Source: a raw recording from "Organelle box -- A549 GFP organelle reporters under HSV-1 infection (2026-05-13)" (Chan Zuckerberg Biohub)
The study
Live human A549 lung adenocarcinoma cells, each well carrying one GFP-tagged organelle marker, were left uninfected or infected with mCherry-tagged herpes simplex virus 1 (HSV-1) at MOI 3 and imaged by spinning-disk confocal.

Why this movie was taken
It is one uninfected control field of the VPS35 set (9 control fields, 15 infected fields from well B4), for comparison with infected fields at the same fixed contrast. Nobody chose it for what it shows. Four panels show one field: top left, GFP-VPS35 (retromer / endosomes), the archive's maximum projection, which may not span the cells' whole depth; top right, label-free phase, one plane; bottom left, the virus's mCherry channel, one plane, no virus added here; bottom right, Hoechst (DNA), one plane. Eight frames at 0, 3, 6, 9, 12, 15, 18 and 21 h after virus was added to the infected wells; 0.352 µm per pixel. Cells can move, divide or detach unseen between frames. Fluorescence is shown with gamma 0.7 and the brightest parts can saturate; bleaching, drift and focus are uncorrected. Fields of one well may overlap and are not independent replicates.

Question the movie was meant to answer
Without virus, what do the VPS35 signal, the cells and their nuclei look like over 21 h, and does anything change?

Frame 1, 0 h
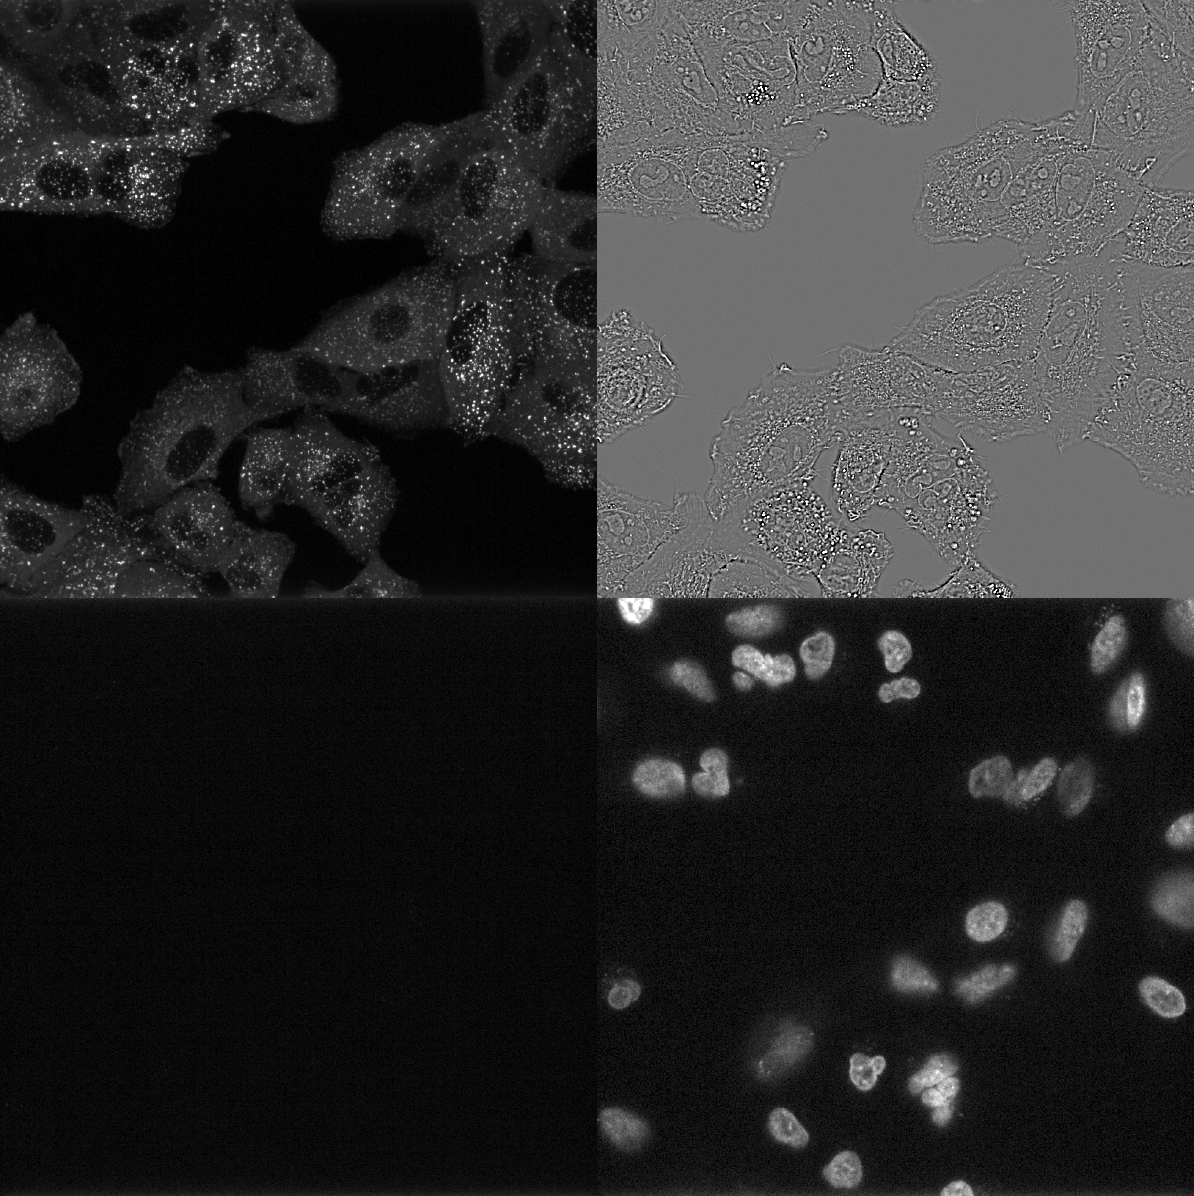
These A549 cells are sorting endosomal cargo with retromer, the complex VPS35 forms with VPS26 and VPS29. In other cells, Rab7 and sorting nexins recruit retromer from the cytosol onto endosomes, where it helps pull receptors and transporters into tubules bound for the Golgi or plasma membrane, sparing them from lysosomal degradation. GFP-VPS35 shows both pools here: bright puncta, probably retromer-coated endosomes, over a diffuse cytosolic haze that is largely excluded from nuclei. The balance varies between neighbours, some packed with bright puncta and others mostly hazy, which could reflect different tagged-protein levels or endosomal load.

The cells lie flat in epithelial islands separated by bare substrate, leaving room to spread, migrate and divide. Phase contrast shows nucleoli and granular cytoplasm, with clusters of refractile vesicles in a few cells. Most nuclei are smooth ovals, but several are lobed or in fragment-like clusters, one with a small satellite body, so abnormal nuclei exist without virus; earlier faulty mitosis is one possible cause. Differences in Hoechst sharpness partly reflect nuclei lying at different heights in a single plane.

The mCherry channel is empty, as expected without virus. The coming 21 h will show how much endosomes, cells and nuclei change without infection.

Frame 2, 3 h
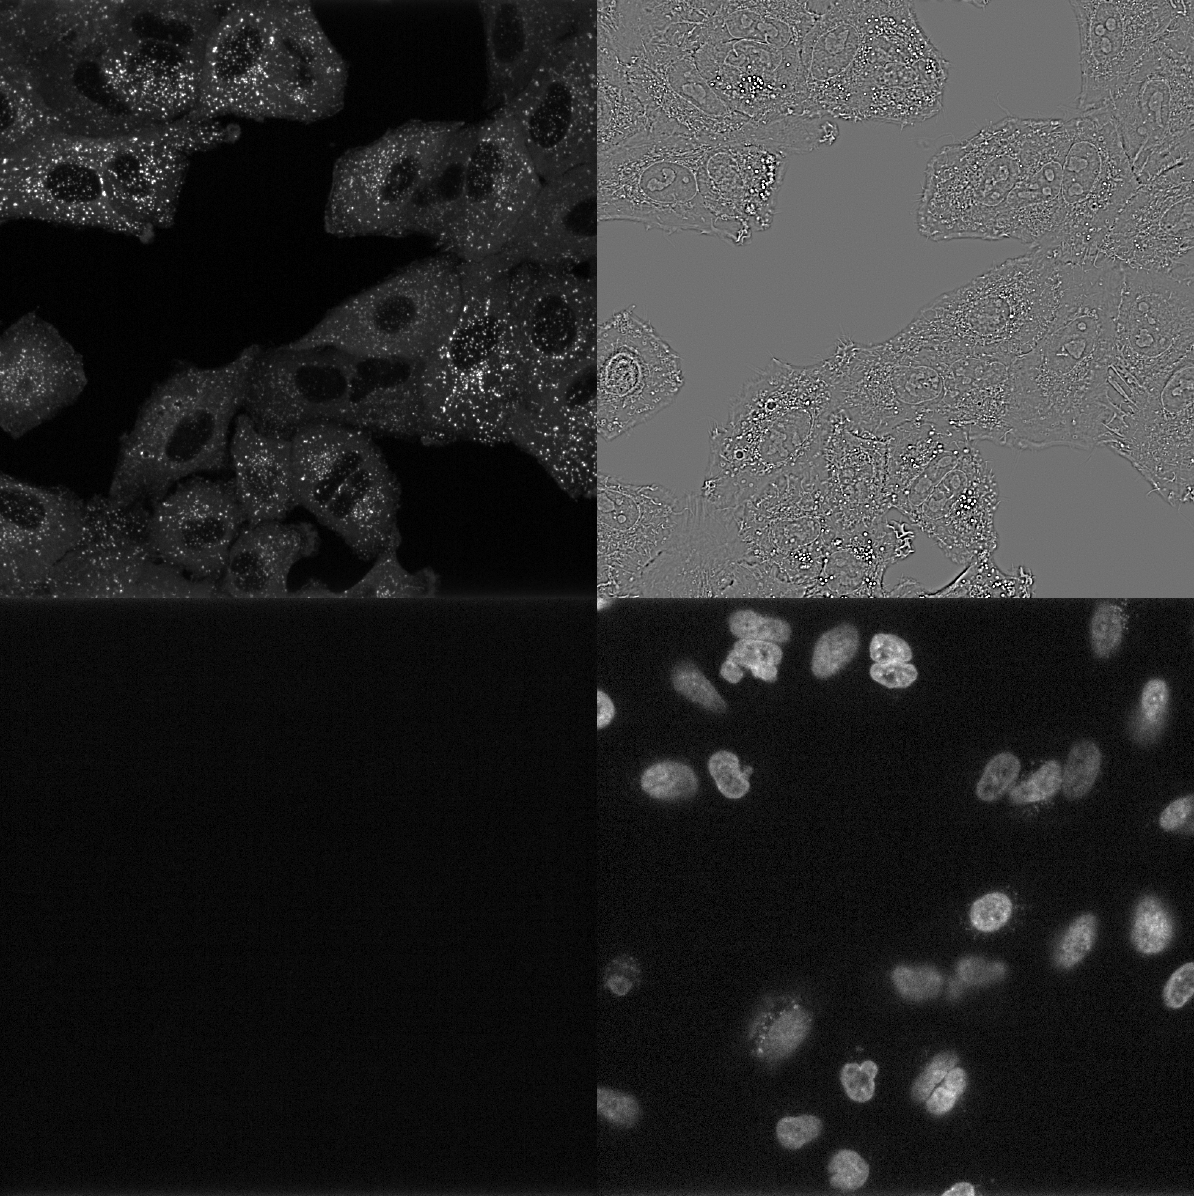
The cells are mainly spreading and shifting against one another, while retromer sorting appears steady. At the upper island's free margin, two domed cell bodies that met along a sharp phase border at 0 h have flattened outward, and their nuclei, apart at 0 h, now lie pressed together. Actin-driven spreading probably draws the cells flat; their combined nuclear area hardly changes, so flattening of the nuclei themselves is not shown. In the lower cluster, a curled cell has extended between its neighbours and closed the crescent of bare substrate beside it, and a ruffling neighbour narrows the space below.

VPS35 keeps its puncta-over-haze pattern. Some cells hold puncta beside the nucleus, probably through ordinary microtubule-based endosome transport.

No condensed mitotic chromosomes are visible. Lobed nuclei reshape without fragmenting further: one bilobed nucleus is now kidney-shaped with a small bud, and the lower "fragment-like" cluster now reads as two closely apposed bodies. Faint Hoechst specks outside several nuclei are clearer, possibly dye in lysosomes or mitochondrial DNA. The isolated cell's dim, small DNA body lies within a sharp, nucleus-shaped phase ring in a tall, domed cell, so it is probably a cut through that cell's own nucleus.

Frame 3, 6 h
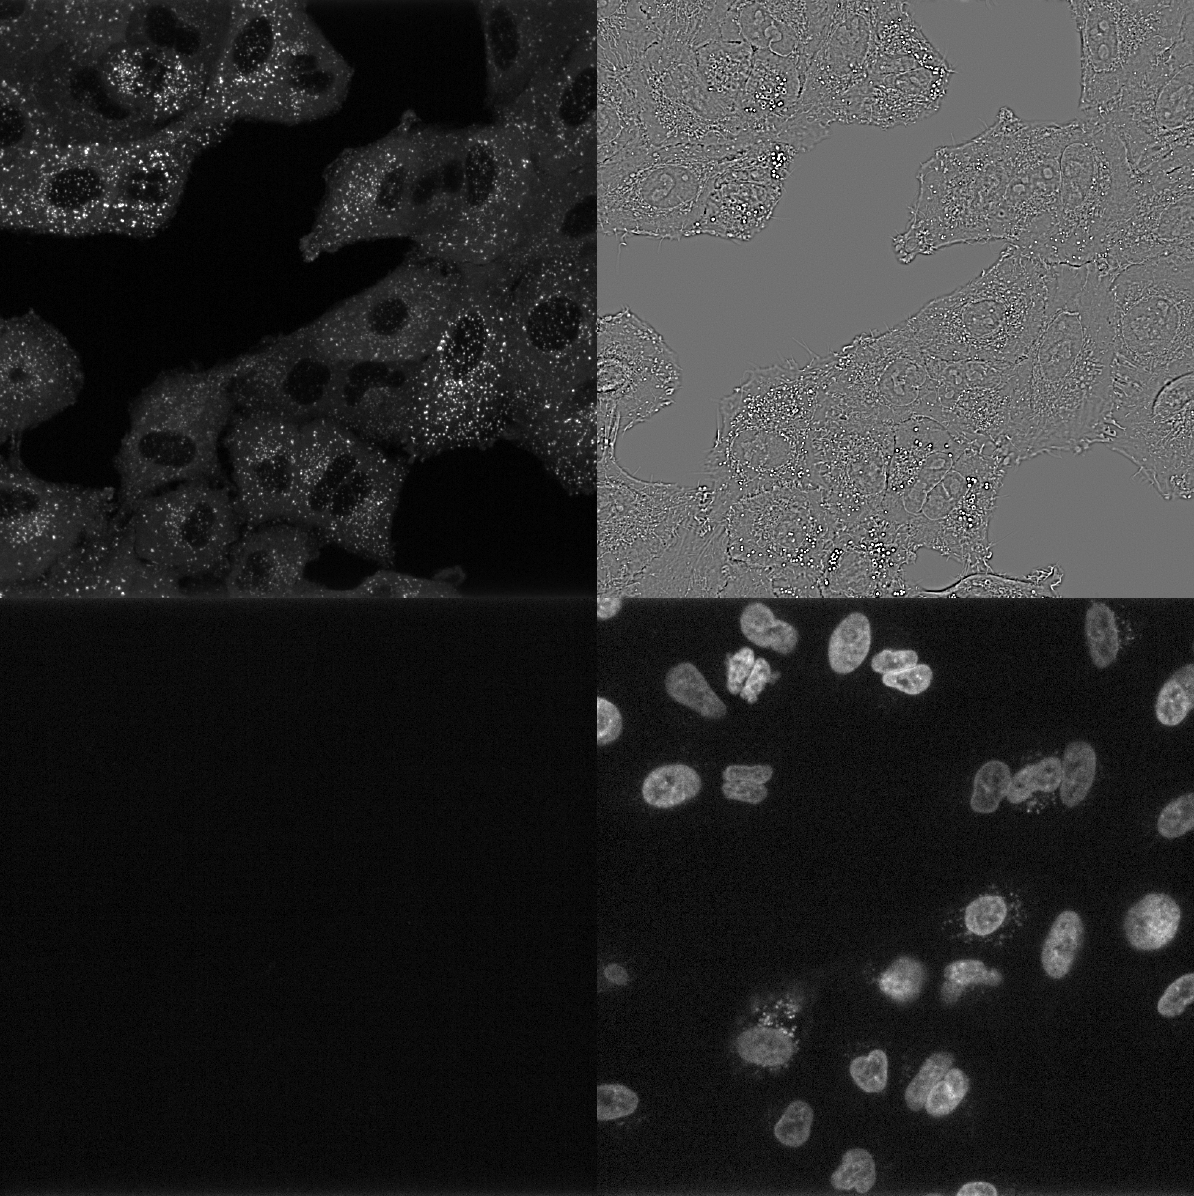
The cells are still spreading and joining up, with retromer sorting essentially unchanged. The central island's free-margin cell pushes out a blunt protrusion at its corner, probably driven by actin at a lamellipodium. The isolated cell now touches its lower neighbour through a narrow strip, while the curled cell in the lower cluster has broadened against the cell beside it. VPS35 remains punctate over haze, and one cell in the right-hand group still concentrates its puncta beside the nucleus.

The kidney-shaped nucleus now appears as two parallel lobes. Its uncondensed chromatin and flat, vesicle-filled cell favour a deep cleft over telophase, although an unseen division cannot be excluded. A neighbouring lobed nucleus is similarly cleft.

Hoechst specks around several nuclei are more numerous, consistent with dye building up in lysosomes, though sharper focus contributes. The isolated cell's DNA body looks smaller, as a single plane cutting a different level of a tall cell's nucleus would show. mCherry stays empty, so these nuclear changes occur without added virus.

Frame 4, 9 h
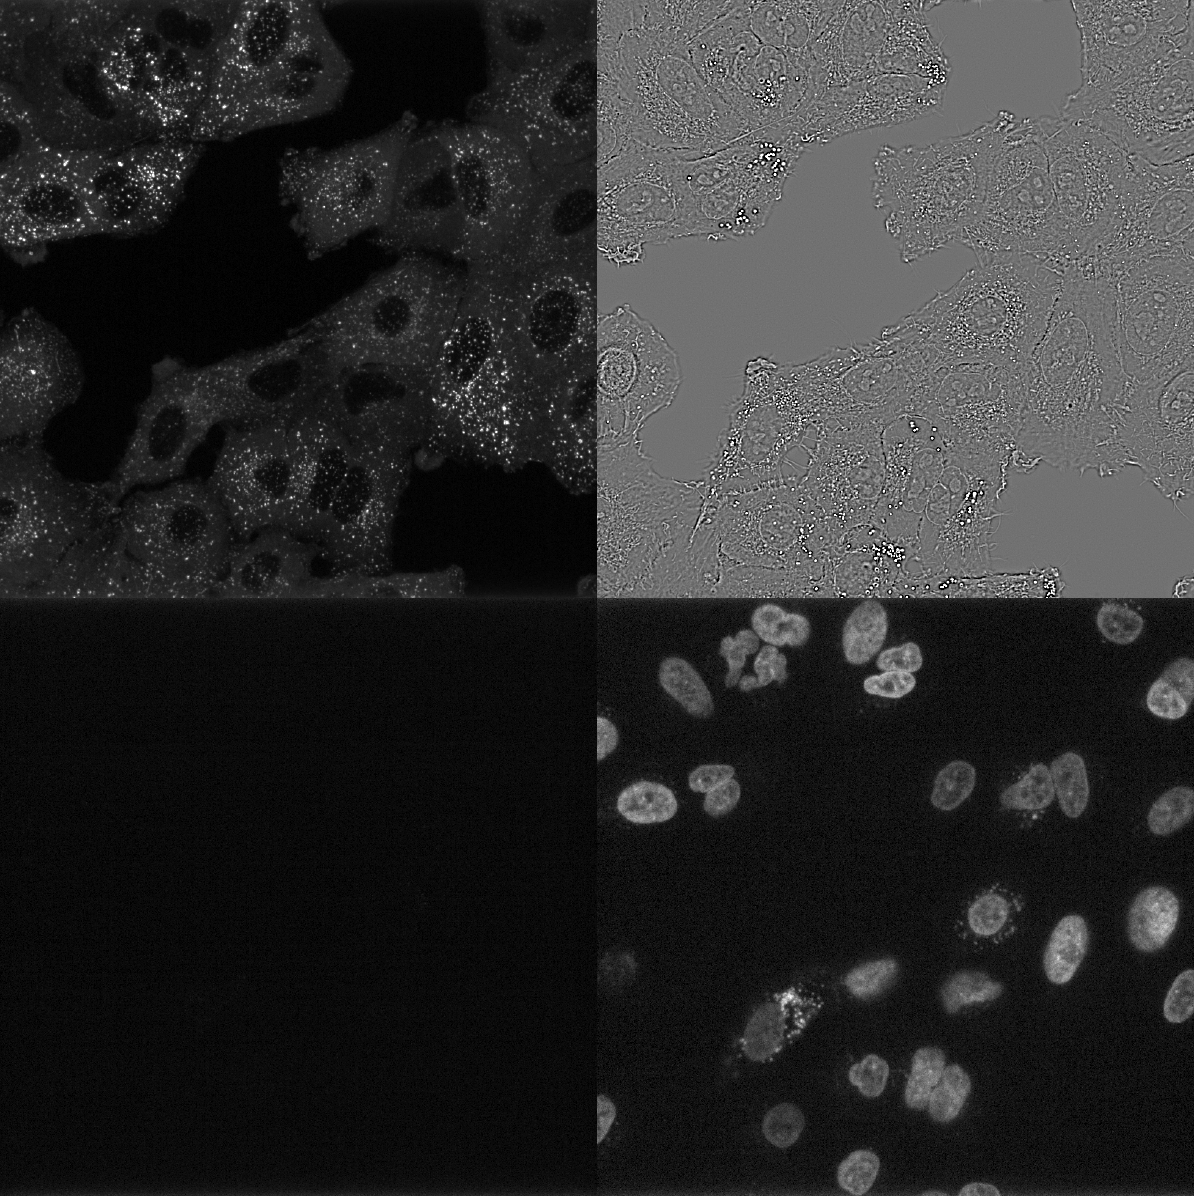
The cells keep migrating into bare substrate. The clearest mover is the central free-margin cell, whose pointed protrusion has become a broad, ruffled front, probably an actin-driven lamellipodium. Its nucleus has followed by roughly 13 µm, pulling away from the adjacent nucleus and making the border between the cells easier to see. VPS35 keeps its puncta-over-haze pattern, so endosomal retromer persists during this movement. In the flattening isolated cell, a few thin VPS35-bearing lines, up to about 8 µm long, lie among the puncta; they may be elongated endosomal tubules, though folds in the membrane could look alike.

Nuclear shape is also mobile. The fragment-like cluster in the upper island has opened into two irregular, lobulated bodies around a gap, without mitotic-looking condensation. The former parallel lobes now resemble two touching ovals, so a binucleate cell is more plausible than my earlier deep-cleft reading suggested.

In the lower-left cell, Hoechst specks have become brighter and gathered beside the nucleus, consistent with dye accumulating in lysosomes. The isolated cell's DNA body is now a broader, faint blur inside the same phase ring, as expected if that cell's own nucleus lies outside the Hoechst plane. mCherry remains empty.

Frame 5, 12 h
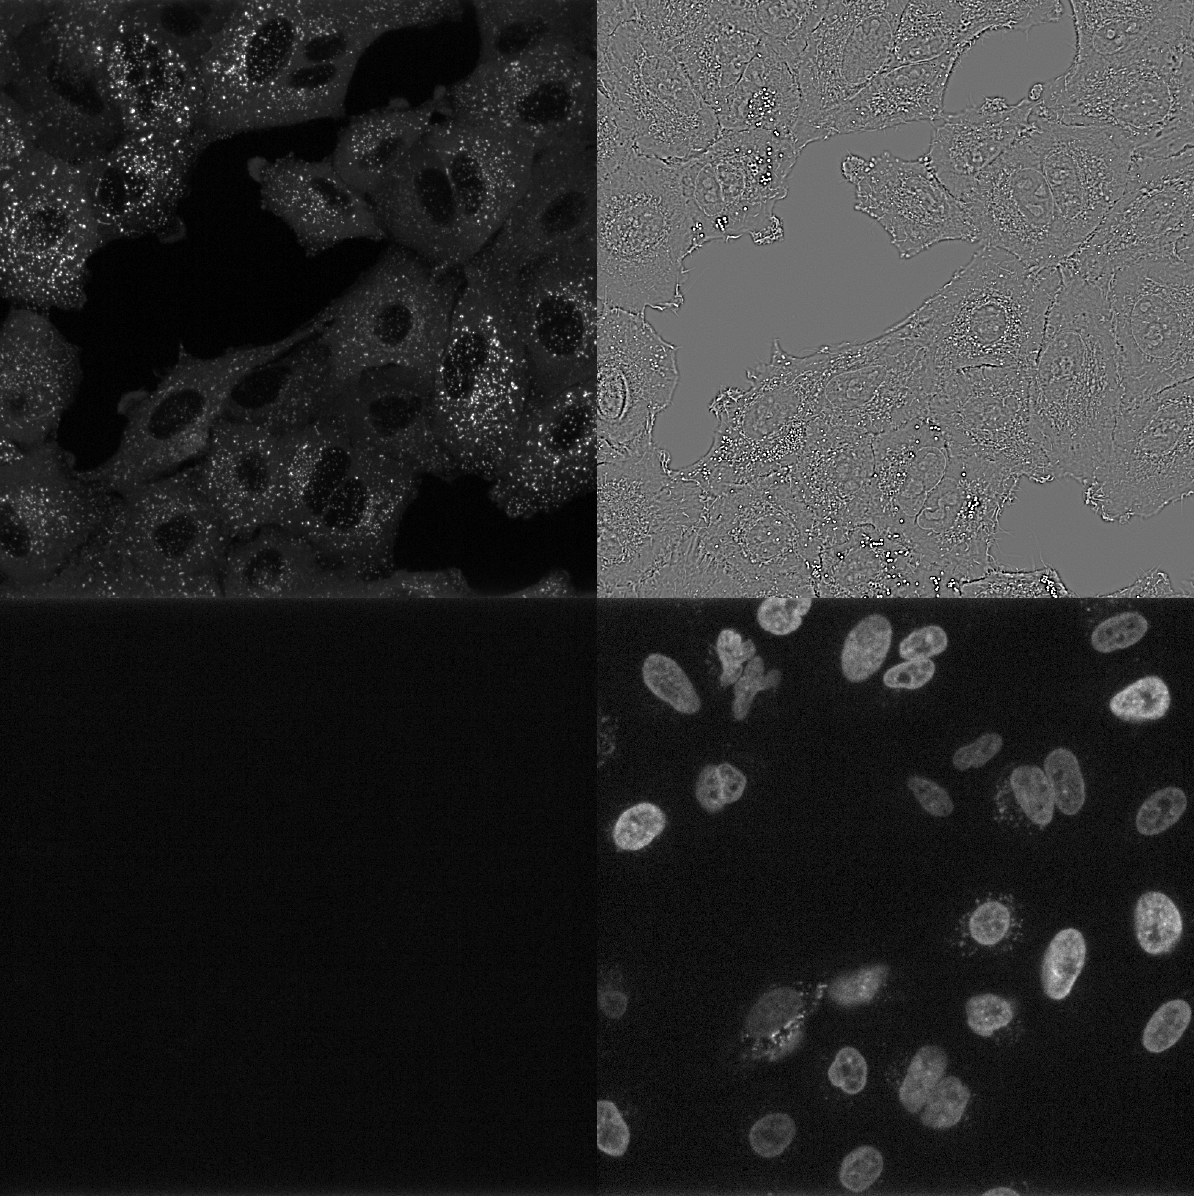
The central free-margin cell has very probably divided between frames. Its single nucleus is replaced by two smaller, similarly dim nuclei about 23 µm apart, each in its own cell body, while the neighbouring nuclear pair remains. The mitosis itself was not seen, and migration of another cell into the spot is less likely. Both presumed daughters carry VPS35 puncta, so retromer-bearing endosomes are present in each. The outer one has a protrusive, ruffled edge facing bare substrate, so it is probably already migrating.

The islands are also merging: the upper island now meets the other daughter, enclosing part of the bare area, and the small gap in the lower cluster has largely closed. Bare substrate falls from about 28% to 21% of the field.

The touching ovals have returned to a compact, bilobed outline, so a binucleate cell and a cleft nucleus both remain possible. Around the lower-left nucleus, Hoechst specks have moved to the opposite side and dimmed, as mobile lysosomes might, though focus could contribute. mCherry remains empty.

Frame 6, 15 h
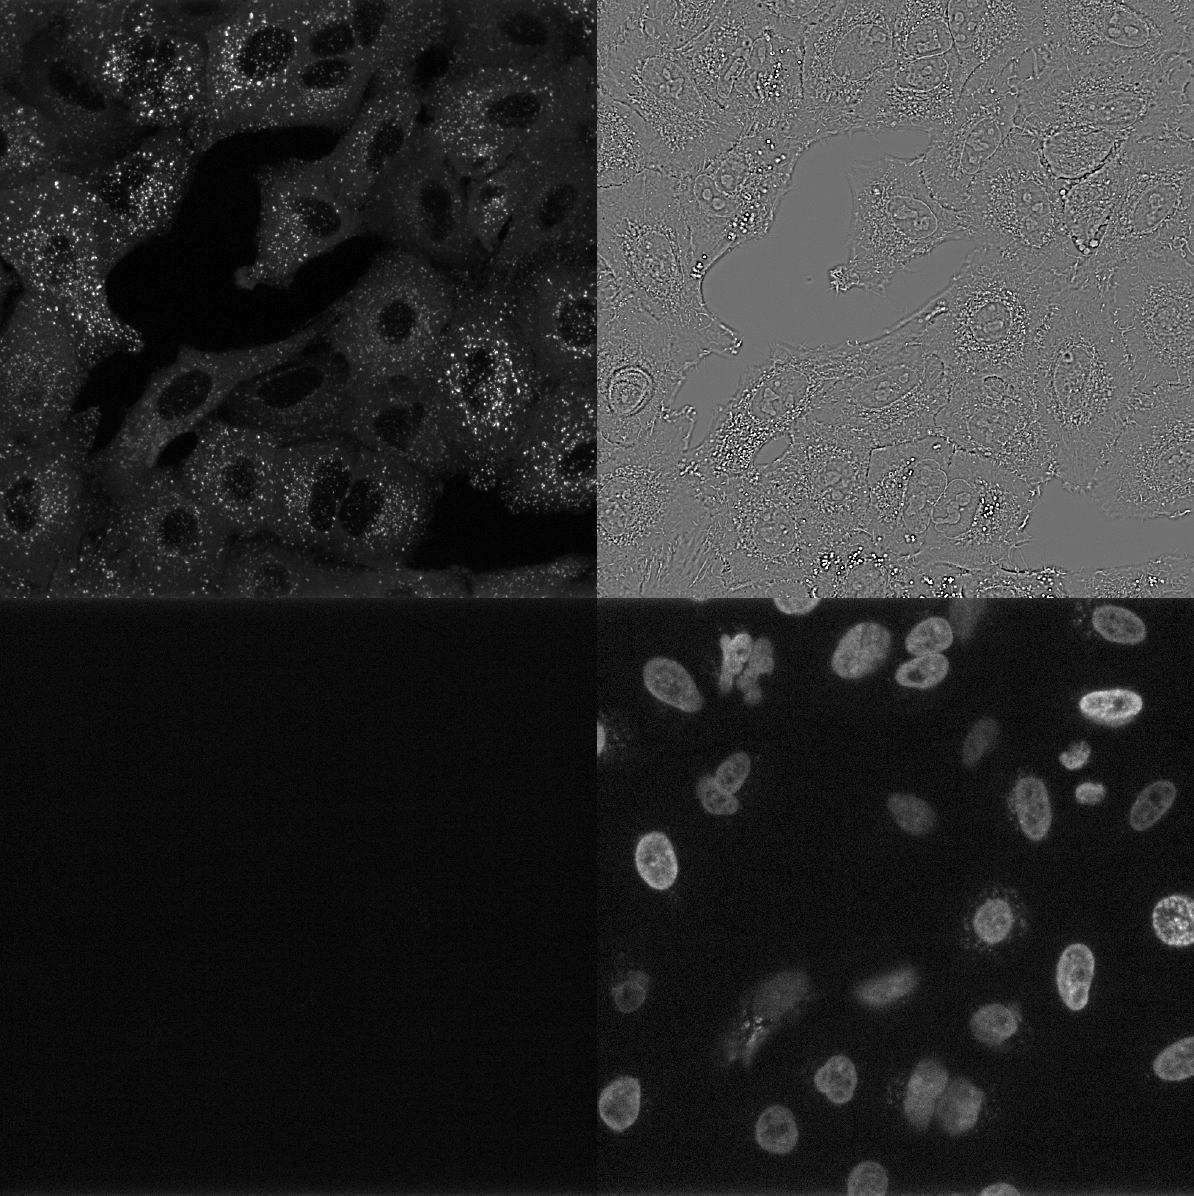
The island has very probably produced a second pair of daughter cells. In the nuclear pair beside the earlier division, one nucleus persists while its partner is replaced by two small, bright nuclei about 14 µm apart. Their compact chromatin, and the rounded outline around the upper one in phase, fit late telophase or early G1. Only one of the pair divided, so these were probably two cells rather than one binucleate cell. A tight cluster of VPS35 puncta beside the lower new nucleus suggests retromer-bearing endosomes passed through mitosis.

The earlier presumed daughters now lie about 35 µm apart, and the outer one has spread, supporting division. The upper bare channel has closed as cells moved in.

At the right edge, a nucleus has become rounder with coarsely clumped chromatin, possibly entering prophase. The bilobed nucleus has opened again into separate-looking bodies, favouring multinucleation. Elsewhere VPS35 remains punctate over haze, and mCherry is empty.

